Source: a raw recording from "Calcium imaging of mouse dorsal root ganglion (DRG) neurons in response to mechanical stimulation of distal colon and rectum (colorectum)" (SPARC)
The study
Colorectum, spinal nerves and DRGs (T12 to S1) are removed together and kept in warm Krebs solution. The colorectum is distended (15 and 60 mmHg), sheared by fluid flow or given chemicals while one whole DRG is filmed, to characterise colorectal sensory neurons and map where they lie.

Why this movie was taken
It is one of many routine recordings across ganglia, mice and stimuli, not chosen for its content. It shows the T12 DRG of a female mouse, 15.7 weeks, saline group. The stimulus, judged from the file name, is probably graded distension (15 to 60 mmHg); onset times are not recorded. VGLUT2 neurons express GCaMP6f (brighter when calcium rises); only a small share of a ganglion's neurons serve the colon. Widefield. Top: fluorescence as deposited, reduced in size. Bottom: same field, aligned, each spot's rise over baseline relative to its surroundings (black none, white 4%), lightly smoothed; it hides whole-field changes, and movement, focus shifts or debris can light it up. 175 frames, 0 to 34.8 s, one kept in 12, so brief events can be missed. Scale unknown; the record's pixel size and frame rate do not fit this file.

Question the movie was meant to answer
Do any neurons in this ganglion change calcium during the recording, and if so which, when and for how long?

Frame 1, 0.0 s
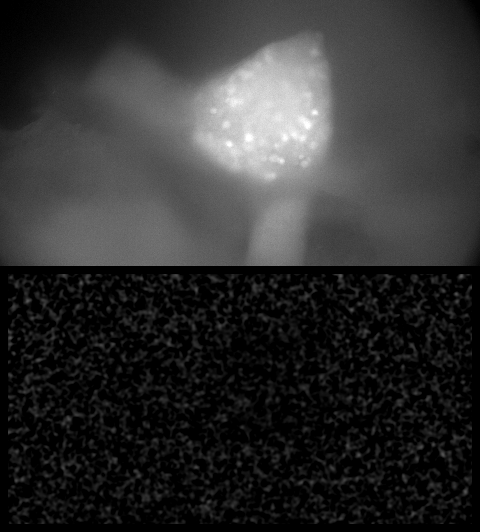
This T12 dorsal root ganglion holds the cell bodies of sensory neurons. Each sends one axon branch to the periphery and another to the spinal cord, and a few at this level serve the colorectum, known from other work to reach it mainly through the lumbar splanchnic nerves. When the gut wall stretches, mechanosensitive endings fire. The spikes travel along the nerve and can invade the soma, where voltage-gated channels admit calcium and GCaMP6f brightens. DRG somata have almost no synapses between them, so a lit soma mostly reports traffic from its own axon. Distension, probably graded from 15 to 60 mmHg here, asks which neurons receive such input, and whether they fire briefly or throughout.

At present the ganglion appears quiet. Dozens of bright somata stand out against a diffuse glow from deeper, out-of-focus neurons and fibres, most densely toward the end where a thick nerve or root trunk leaves; a second, blurred trunk leaves the opposite flank. Their steady brightness does not show firing: it could reflect high indicator expression, high resting calcium or a damaged cell. The rise-over-baseline map shows only faint speckle, equally present outside the ganglion, so no neuron stands above its baseline yet.

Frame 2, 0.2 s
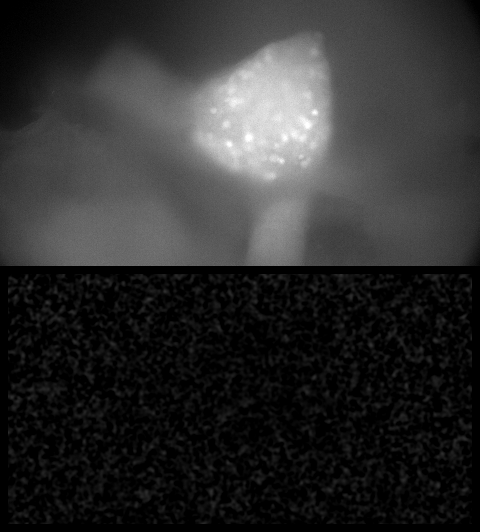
The ganglion's neurons stay quiet over this fifth of a second: the same somata are bright at the same levels, and none rises above its baseline. The faint speckle in the rise map has rearranged completely and is at least as strong over the surrounding tissue as over the ganglion, so it is noise. A soma that had fired a burst should stay lit longer than this, because GCaMP6f signals in cell bodies generally take several tenths of a second or more to fade.

The lack of signal fits a colorectum that has not yet been stretched, but it cannot establish that. Any colonic afferents here could also be below threshold, or firing a few spikes that admit too little calcium to detect.

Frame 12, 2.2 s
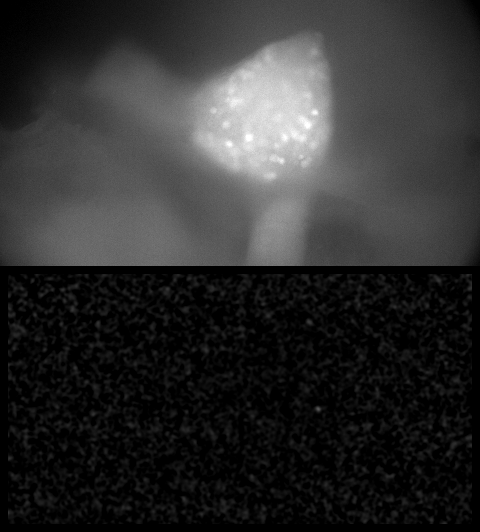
One neuron probably goes through a small calcium rise here, the first candidate response in this ganglion. The cell lies on the flank opposite the blurred trunk, toward the end where the sharper trunk leaves. A compact spot is already there by about 0.4 to 0.8 s, builds to roughly 1.5% near 2.0 s and is just past its peak at 2.2 s. Its staying in one place for nearly 2 s separates it from the noise, which reshuffles every frame.

The soma's own fluorescence rises by only about 2 to 3%, so the change is easier to measure than to see. In related lumbosacral ganglia, one spike usually raises GCaMP6f by more than 3% and the signal fades within 1 to 2 s (PMC6513768), so a few spikes could produce this. A slight shift of tissue is a poor explanation, because the ganglion holds still and no paired loss appears beside the spot. One cell cannot show whether the colorectum was stretched: the spikes could be spontaneous or come from another target. A second, fainter spot has just appeared near the ganglion's narrow pole, too new to judge.

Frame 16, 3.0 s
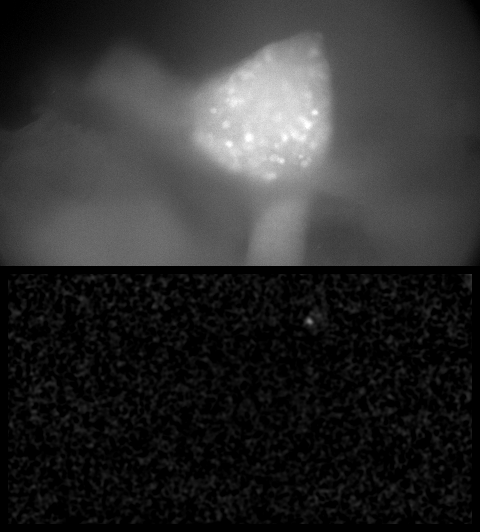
A second neuron, near the ganglion's narrow pole opposite the sharper trunk, is now building a calcium rise, the clearest signal so far. It starts at about 1.8 s and climbs over 1.2 s to roughly 2% in the rise map, about 4% in the soma's own fluorescence, with no decline yet. A gradual climb like this is probably calcium summing from successive spikes, whereas one spike would usually give a quick step and then decay; in related ganglia such summing appears once firing exceeds about one spike every 2 s (PMC6513768). No conspicuously bright soma or steep edge sits at this spot, so a small shift is a weak explanation here. The fainter glow beside it, toward the pole, could be scattered light or a deeper neighbour joining in.

The first candidate is meanwhile fading, from its peak near 2.0 s to less than a third of that by 3.0 s, as expected when calcium is cleared after a brief burst. The two cells rise at different times, so their axons probably carry separate spike trains. Whether distension drives either is still unknown.

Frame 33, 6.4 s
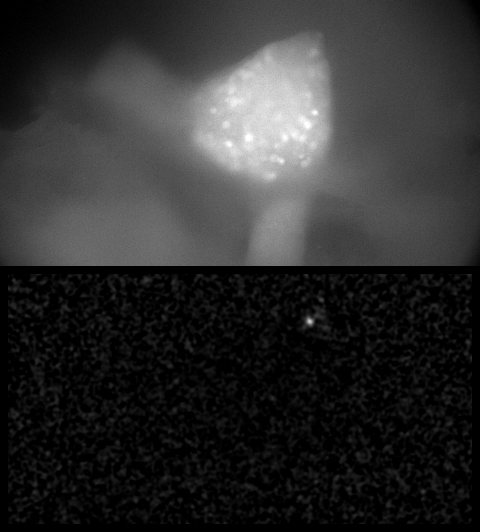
The second neuron, near the narrow pole, is holding its calcium high and still adding to it. It stays lit throughout these 3.4 s, swells to about 2.4% near 4.0 s, eases back to about 1.9% by 5.0 s, then strengthens to roughly 3% by 6.4 s, or between 5 and 6% in the soma's own fluorescence. One early burst would have faded by now, so its axon is likely still delivering spikes, at a rate that varies, with calcium entering faster than the cell clears it. A slowly adapting stretch receptor under held or rising pressure could do this, but so could ongoing spontaneous firing. Slow focus drift is unlikely, because the spot stays compact and other somata do not rise with it.

The fainter glow around it, toward the ganglion's edge, builds along with the soma. Light from this cell spreading through the tissue is therefore its most plausible source, and it would look stronger near the edge, where the background is dimmer. The first candidate is dark again, and no other neuron rises convincingly, so sustained activity is confined to one visible cell.

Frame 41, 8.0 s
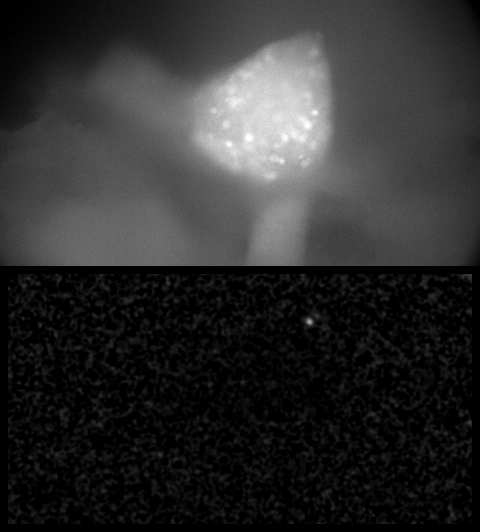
The second neuron, near the narrow pole, has passed its peak and is losing calcium, though it is still well loaded. Its soma reaches about 3.3% near 6.8 s, more than 6% in its own fluorescence, is about 3% at 7.4 s and falls to about 2.4% by 8.0 s. Calcium clearance by pumps and mitochondria now exceeds entry, probably because the axon is delivering spikes more slowly or has stopped. Adaptation of a stretch ending under constant pressure would look like this, but so would a fall in pressure or a natural lull in spontaneous firing.

The glow beside it, toward the edge, fades as the soma does, which again fits light spreading from this one cell and gives no good evidence of a second active cell there. Every other neuron stays at baseline, and this cell's signal has now lasted about 6 s.

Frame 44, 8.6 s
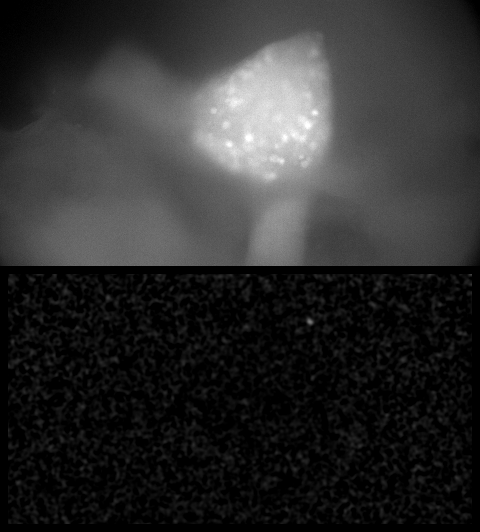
The second neuron, near the narrow pole, goes on losing calcium. Its soma dims over these 0.6 s from about 2.4% to 1.7%, continuing the decline that began near 7 s, while staying compact and in the same place. Pumps, exchangers and mitochondria are therefore removing calcium faster than spikes bring it in.

At this rate the signal would shrink to about a third in roughly 2 s. In related ganglia, GCaMP6f returns to baseline within 1 to 2 s of a spike (PMC6513768), so this fall is somewhat slow. That fits an axon still firing, but less often. It also fits one that has stopped, because after several seconds of loading a soma can clear calcium slowly as mitochondria release what they stored. Adaptation, falling gut pressure or the end of a spontaneous train would all look alike here. A focus change is less likely, since the other bright somata keep their sharpness. No other neuron rises.

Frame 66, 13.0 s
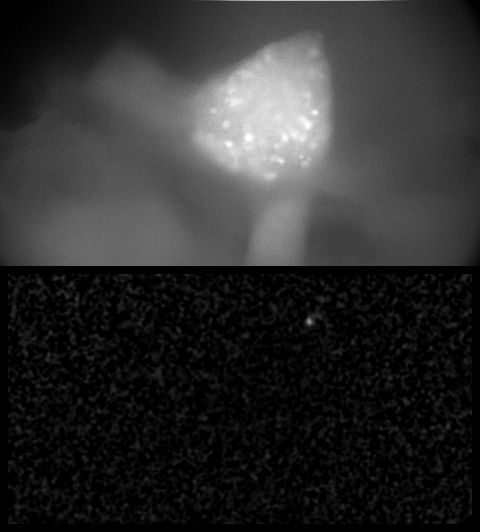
The second neuron, near the narrow pole, is loading calcium again after coming close to rest. Its soma keeps dimming to roughly 0.6% near 10.4 s, turns upward by 10.8 s, passes 1.7% at 11.4 s and levels off at about 2.1% from 12.0 to 13.0 s, or about 4% in its own fluorescence. Clearance cannot reverse itself like this, so the axon has probably resumed or sped up its firing, with spikes again bringing calcium in faster than it is removed.

Two slow waves do not fit simple adaptation to one steady pressure. A new pressure step, a contraction of the gut wall or spontaneous bursting could each restart firing, and nothing here separates them.

The fainter glow toward the edge returns with the second wave, as it accompanied the first. That pairing favours light spreading from this soma, though a co-active neighbour is still possible. Tissue movement is a poor explanation for either, because the ganglion barely shifts and the soma does not lie on a steep edge. No other neuron rises.

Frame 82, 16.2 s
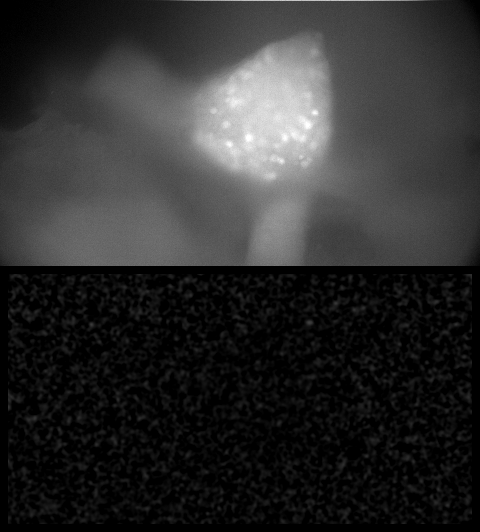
The second neuron, near the narrow pole, is ending its second calcium wave. Its soma holds around 2% until about 14.4 s, halves by 15.2 s, pauses near 1.1% and is about 0.8% at 16.2 s. Entry and clearance were therefore roughly balanced for over two seconds, then entry fell, probably because the axon slowed sharply or stopped firing. The first half of this drop is steeper than the first wave's decline, but over the whole fall the two are similar, so both may simply show how fast this soma clears calcium, with a few late spikes causing the pause.

The first candidate, on the flank toward the sharper trunk, probably becomes active again. Its spot reappears at about 14.8 s, builds to 0.65% by 16.0 s and is fading at 16.2 s, weaker than its first rise. A short run of spikes separate from the other cell's would explain it.

The second neuron's waves last about 8 s and 6 s. Slow gut contractions or intrinsic bursting could cause such repeats, but two waves do not establish a rhythm. The glow toward the edge fades along with the soma.

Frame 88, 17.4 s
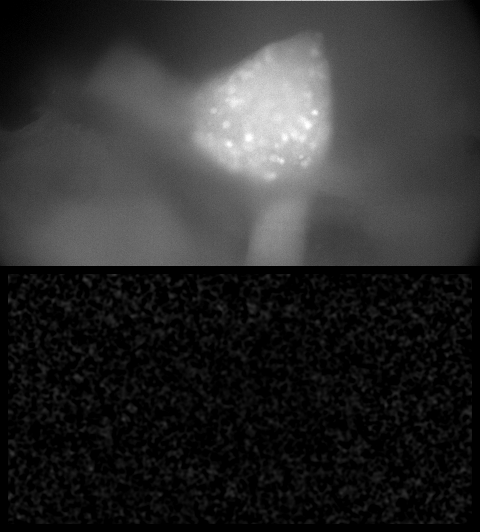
The second neuron, near the narrow pole, clears its remaining calcium, and by 17.4 s the whole ganglion is quiet. The signal in its soma, about 0.8% at 16.2 s, shrinks to 0.5% by 16.6 s, lingers there until about 17.0 s and sinks into the noise by 17.4 s. Calcium entry has probably stopped, or the axon is delivering too few spikes to detect. The slow last stretch could reflect a spike or two still arriving, or stored calcium leaking back from mitochondria.

This low is deeper than the one between the two waves, when the soma never fell below about 0.6%. The return to baseline also makes a steady focus drift a poor explanation for the two waves.

The first candidate's weak second rise fades over the same second. Silence here does not show that the colorectum has been released: an adapted ending or a pause between spontaneous bursts would look the same.

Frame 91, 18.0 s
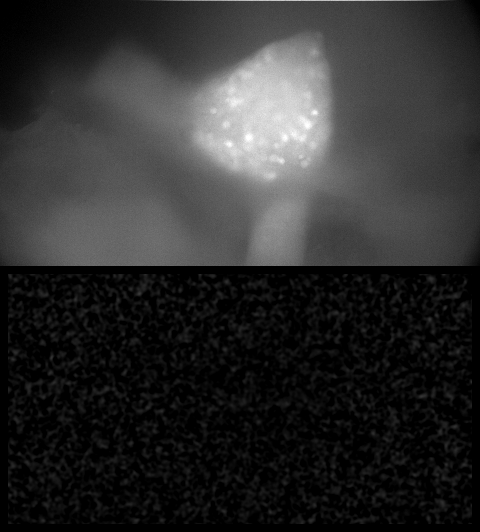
The ganglion stays quiet over these 0.6 s. The second neuron, near the narrow pole, shows no third rise, and no other soma stands above its baseline. The faint speckle changes from frame to frame and is no stronger over the ganglion than over the surrounding tissue, so it carries no sign of firing.

With its calcium near rest for at least this long, the second neuron's axon is probably silent or delivering only scattered spikes, each admitting too little calcium to detect through the out-of-focus glow. The pause is still too short to tell the end of its activity from a gap before another wave, and it says nothing about whether the colorectum is still distended.

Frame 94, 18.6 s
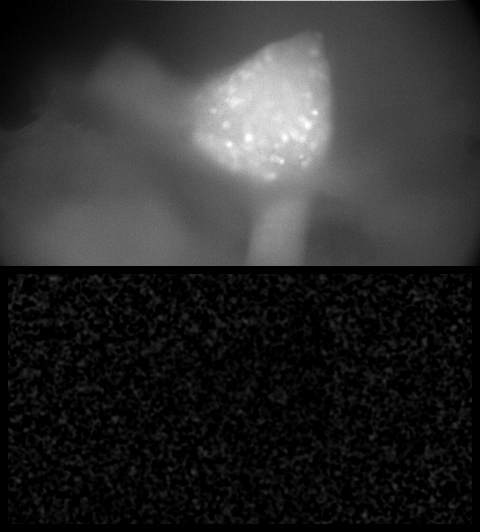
The ganglion remains at rest for another 0.6 s. The second neuron, near the narrow pole, does not start a third rise, the first candidate stays dark after its weak return near 16 s, and no other soma stays above its baseline from one frame to the next.

The second neuron has now been near rest for a little over 1 s. That is no longer than the low between its two waves, but this time the residual signal of 0.6% or more is missing. Its axon has therefore probably stopped firing or is delivering only scattered spikes, rather than merely slowing within one continuous discharge. A slow gut contraction or spontaneous bursting could still bring another wave, since two waves set no expected interval. The speckle is weaker over the bright ganglion than around it, so a compact rise of 1% should show here. A smaller one, or one in a deep, blurred neuron, could still be missed.

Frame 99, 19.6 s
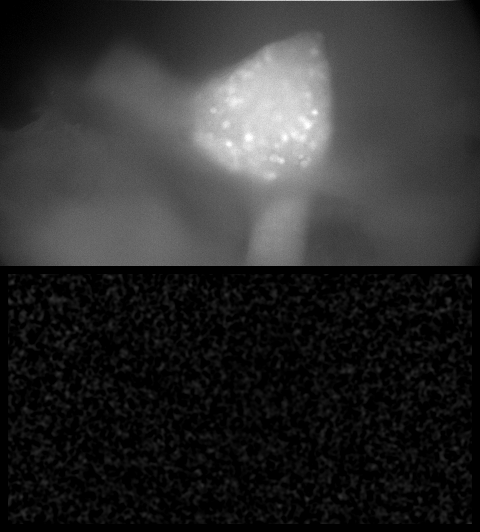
The ganglion stays at rest for another second. The second neuron, near the narrow pole, has now shown no detectable rise for just over 2 s. The first candidate also stays dark, and no other soma holds a rise from one frame to the next.

The timing is becoming informative. The second neuron's two waves began near 1.8 s and 10.6 s, so a regular driver, such as a rhythmic gut contraction or a pacemaker-like burst in the axon, would start a third at about 19.4 s. None is visible at 19.6 s, but with a single interval to go on and a slow, gradual onset, this does not yet count against a rhythm. If the cell stays silent well beyond that time, irregular firing or a response to a stimulus that has ended or adapted would become more likely.

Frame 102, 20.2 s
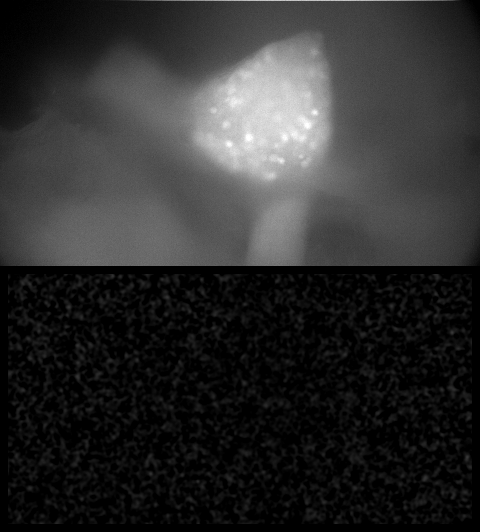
The ganglion stays at rest for another 0.6 s. The second neuron, near the narrow pole, shows no third rise, and no other soma gains a convincing one. The remaining speckle reshuffles between frames and is weaker over the ganglion than around it.

The second neuron has now been quiet for nearly 3 s and is just past the time, about 19.4 s, when a strictly regular driver would have restarted it. Because its rises build gradually, a delay of a second or so would still fit a loose rhythm.

A dark soma is not strictly a silent axon. In other DRG work, spikes are filtered where the axon branches within the ganglion (PMC9847955), and in a model of an unmyelinated sensory neuron a slow calcium-activated potassium current lowers the rate that can pass (PMC4686302). Spikes that fail before reaching the soma would go unseen here, though an axon that has stopped or nearly stopped firing remains the simpler reading.

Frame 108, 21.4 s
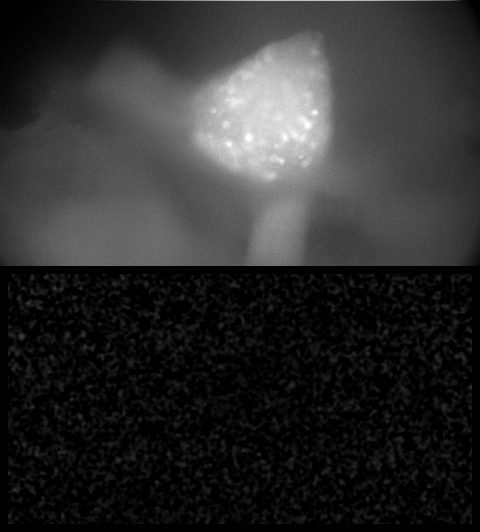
A small new calcium rise is probably starting in a third cell, in the ganglion's interior just inward from the first candidate. A faint compact spot appears there at about 21.2 s and is near 0.6% at 21.4 s, above the reshuffling noise but too recent to judge by itself. The first candidate also flickers for about half a second near 21.2 s, at about 0.5%. Spikes reaching each soma could explain both, and each is at the edge of detection.

The second neuron does not rise. It has been quiet for 4 s, and a strictly regular third wave is 2 s overdue. Both earlier waves became visible within about a second of starting, so slow onset alone no longer explains the absence well. This weakens a clock-like driver, though gut contractions and spontaneous bursts often vary in interval.

A stimulus that has ended or adapted fits equally well. So does lowered excitability: in leech touch cells, repeated firing drives the sodium pump and hyperpolarises the membrane (PMC6890822). Calcium near rest cannot tell these apart.

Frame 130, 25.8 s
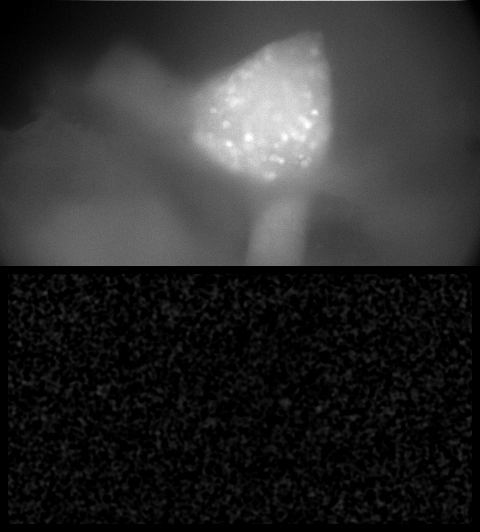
Weak calcium signals come and go in two cells, while the second neuron stays quiet. The third cell, in the interior, peaks at about 0.8% at 21.8 s and fades over the next second, the shape of a brief spike train followed by clearance. The first candidate then rises again from 22.4 to about 24 s, at 0.8 to 0.9%, and once more at 25.8 s. It returns to the same place each time and neighbouring bright somata do not change with it, so intermittent low-rate firing is more likely than noise or movement. Nothing shows whether this firing is spontaneous or driven from the gut.

Over the bright soma nearby, toward the sharper trunk, a fainter excess grows gradually to about 0.6% without distinct bursts. Firing normally gives quicker rises, so slow drift or uneven bleaching is a better explanation.

The second neuron has now been quiet for more than 8 s, and a regular third wave is over 6 s overdue. A steady rhythm is unlikely. Lost or adapted drive, or irregular spontaneous firing, is probably simpler.

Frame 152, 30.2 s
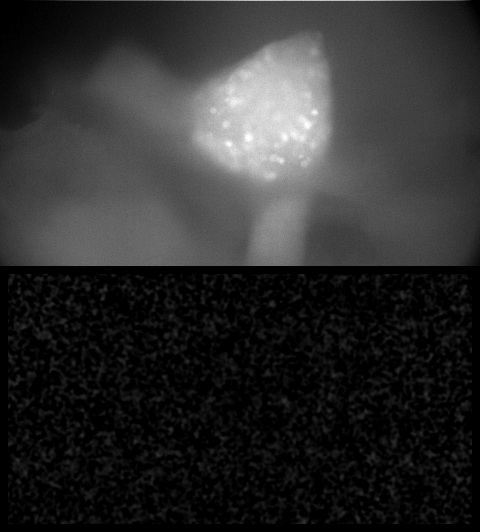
The first candidate fires weakly once more at the start of this interval, then most of the ganglion is quiet. Its spot reaches about 0.9% at 26.0 s, fades over the next second, and reappears at about 0.5% at 30.2 s. Short runs of a few spikes, each cleared within about a second, would produce this pattern. The intervals are irregular, which fits spontaneous firing, but repeated weak input from the periphery is not excluded.

The second neuron, near the narrow pole, has now been quiet for about 13 s, longer than either of its waves. By the interval between their onsets, a fourth wave would also have been due by about 28 s. Its activity therefore looks like a limited episode, either a response to a stimulus that ended or adapted, or irregular spontaneous firing.

The faint excess over the bright soma toward the sharper trunk is present throughout, at 0.4 to 0.8%. It neither bursts nor decays. Its own fluorescence barely changes while the ganglion around it bleaches slowly, so I do not count it as firing.

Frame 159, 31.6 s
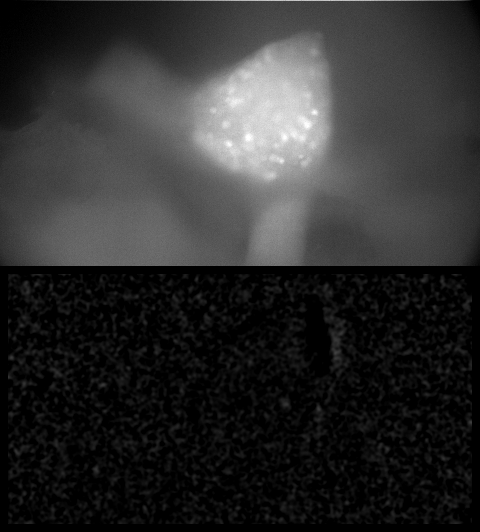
The ganglion's flank beside the narrow pole is probably moving or being shaded briefly, not firing. A band just inside its edge loses signal from about 31.2 s and lengthens by 31.6 s, while a strip just outside the ganglion, where there are no somata, rises by under 1%. Neurons losing calcium together would not raise signal outside the capsule, although measuring against surroundings exaggerates the pair. A tug through the attached nerve, a change in bath flow or material drifting past could do this; it does not prove gut movement. The second neuron lies near this band, so its silence can no longer be judged confidently.

Toward the sharper trunk, the first candidate is probably active again: about 0.5% at 30.2 to 30.6 s, before the disturbance, and about 0.8% from 31.2 s. It lies outside the dark band, and the small drift of the ganglion at this time would dim its spot rather than brighten it, so firing remains the better reading. The bright soma keeps its slow excess of 0.6 to 0.7%, unchanged by the disturbance.

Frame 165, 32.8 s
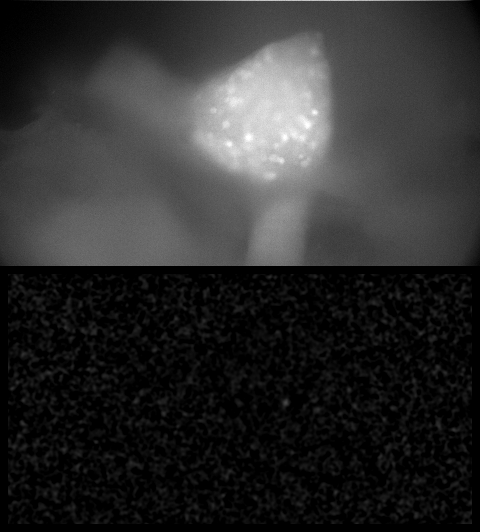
The first candidate, on the flank toward the sharper trunk, goes on firing weakly. Its spot stays near 0.8% until about 31.8 s, sinks to 0.2% by 32.4 s and is back at about 0.6% by 32.8 s, after the flank disturbance has gone. That separates the two and supports short runs of spikes with clearance between them.

The bright soma nearby, also toward the sharper trunk, carries an excess of 0.6 to 0.9%. This has crept up over many seconds and shows no burst or decay, so it is weak evidence of activity. Very slow calcium gain is possible, but a bright cell that bleaches less than its surroundings, or drifts slightly in focus, would look the same.

The flank disturbance lasts only about 1.5 s. Its paired loss and gain slides along the edge toward the sharper trunk, fading after 32.0 s. A brief tug or bath flow fits, but so does something drifting past in the bath; neuronal firing does not. The second neuron can be judged again and remains at rest.

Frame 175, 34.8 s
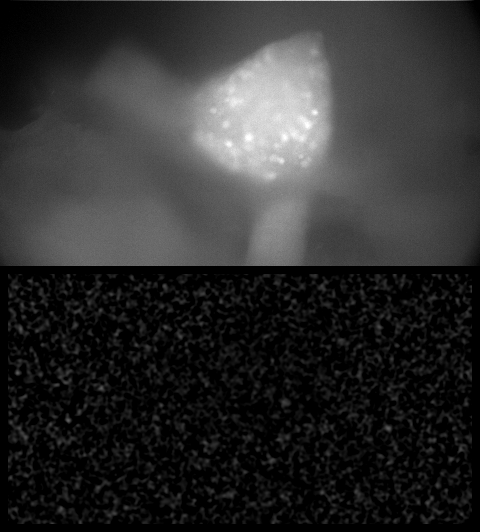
The first candidate, on the flank toward the sharper trunk, ends its last weak run of firing as the recording closes: its spot stays near 0.6% until 33.6 s and is in the noise by about 34.0 s. The bright soma nearby keeps an excess of 0.6 to 0.9% to the end. It never decays, so slow drift or uneven bleaching explains it better than spikes. By 34.8 s the speckle has strengthened everywhere, including outside the ganglion, so that increase is not firing.

The second neuron, near the narrow pole, stays at rest, with no further wave for about 17 s. Over the whole recording, it gives the strongest calcium changes: two waves, from about 2 to 10 s and 11 to 17 s. The first candidate is weaker but returns repeatedly at one place, so it is probably an intermittently firing neuron. The interior cell's single rise near 21.8 s is tentative, and the bright soma is doubtful. Without stimulus times, none can be assigned to colorectal stretch.

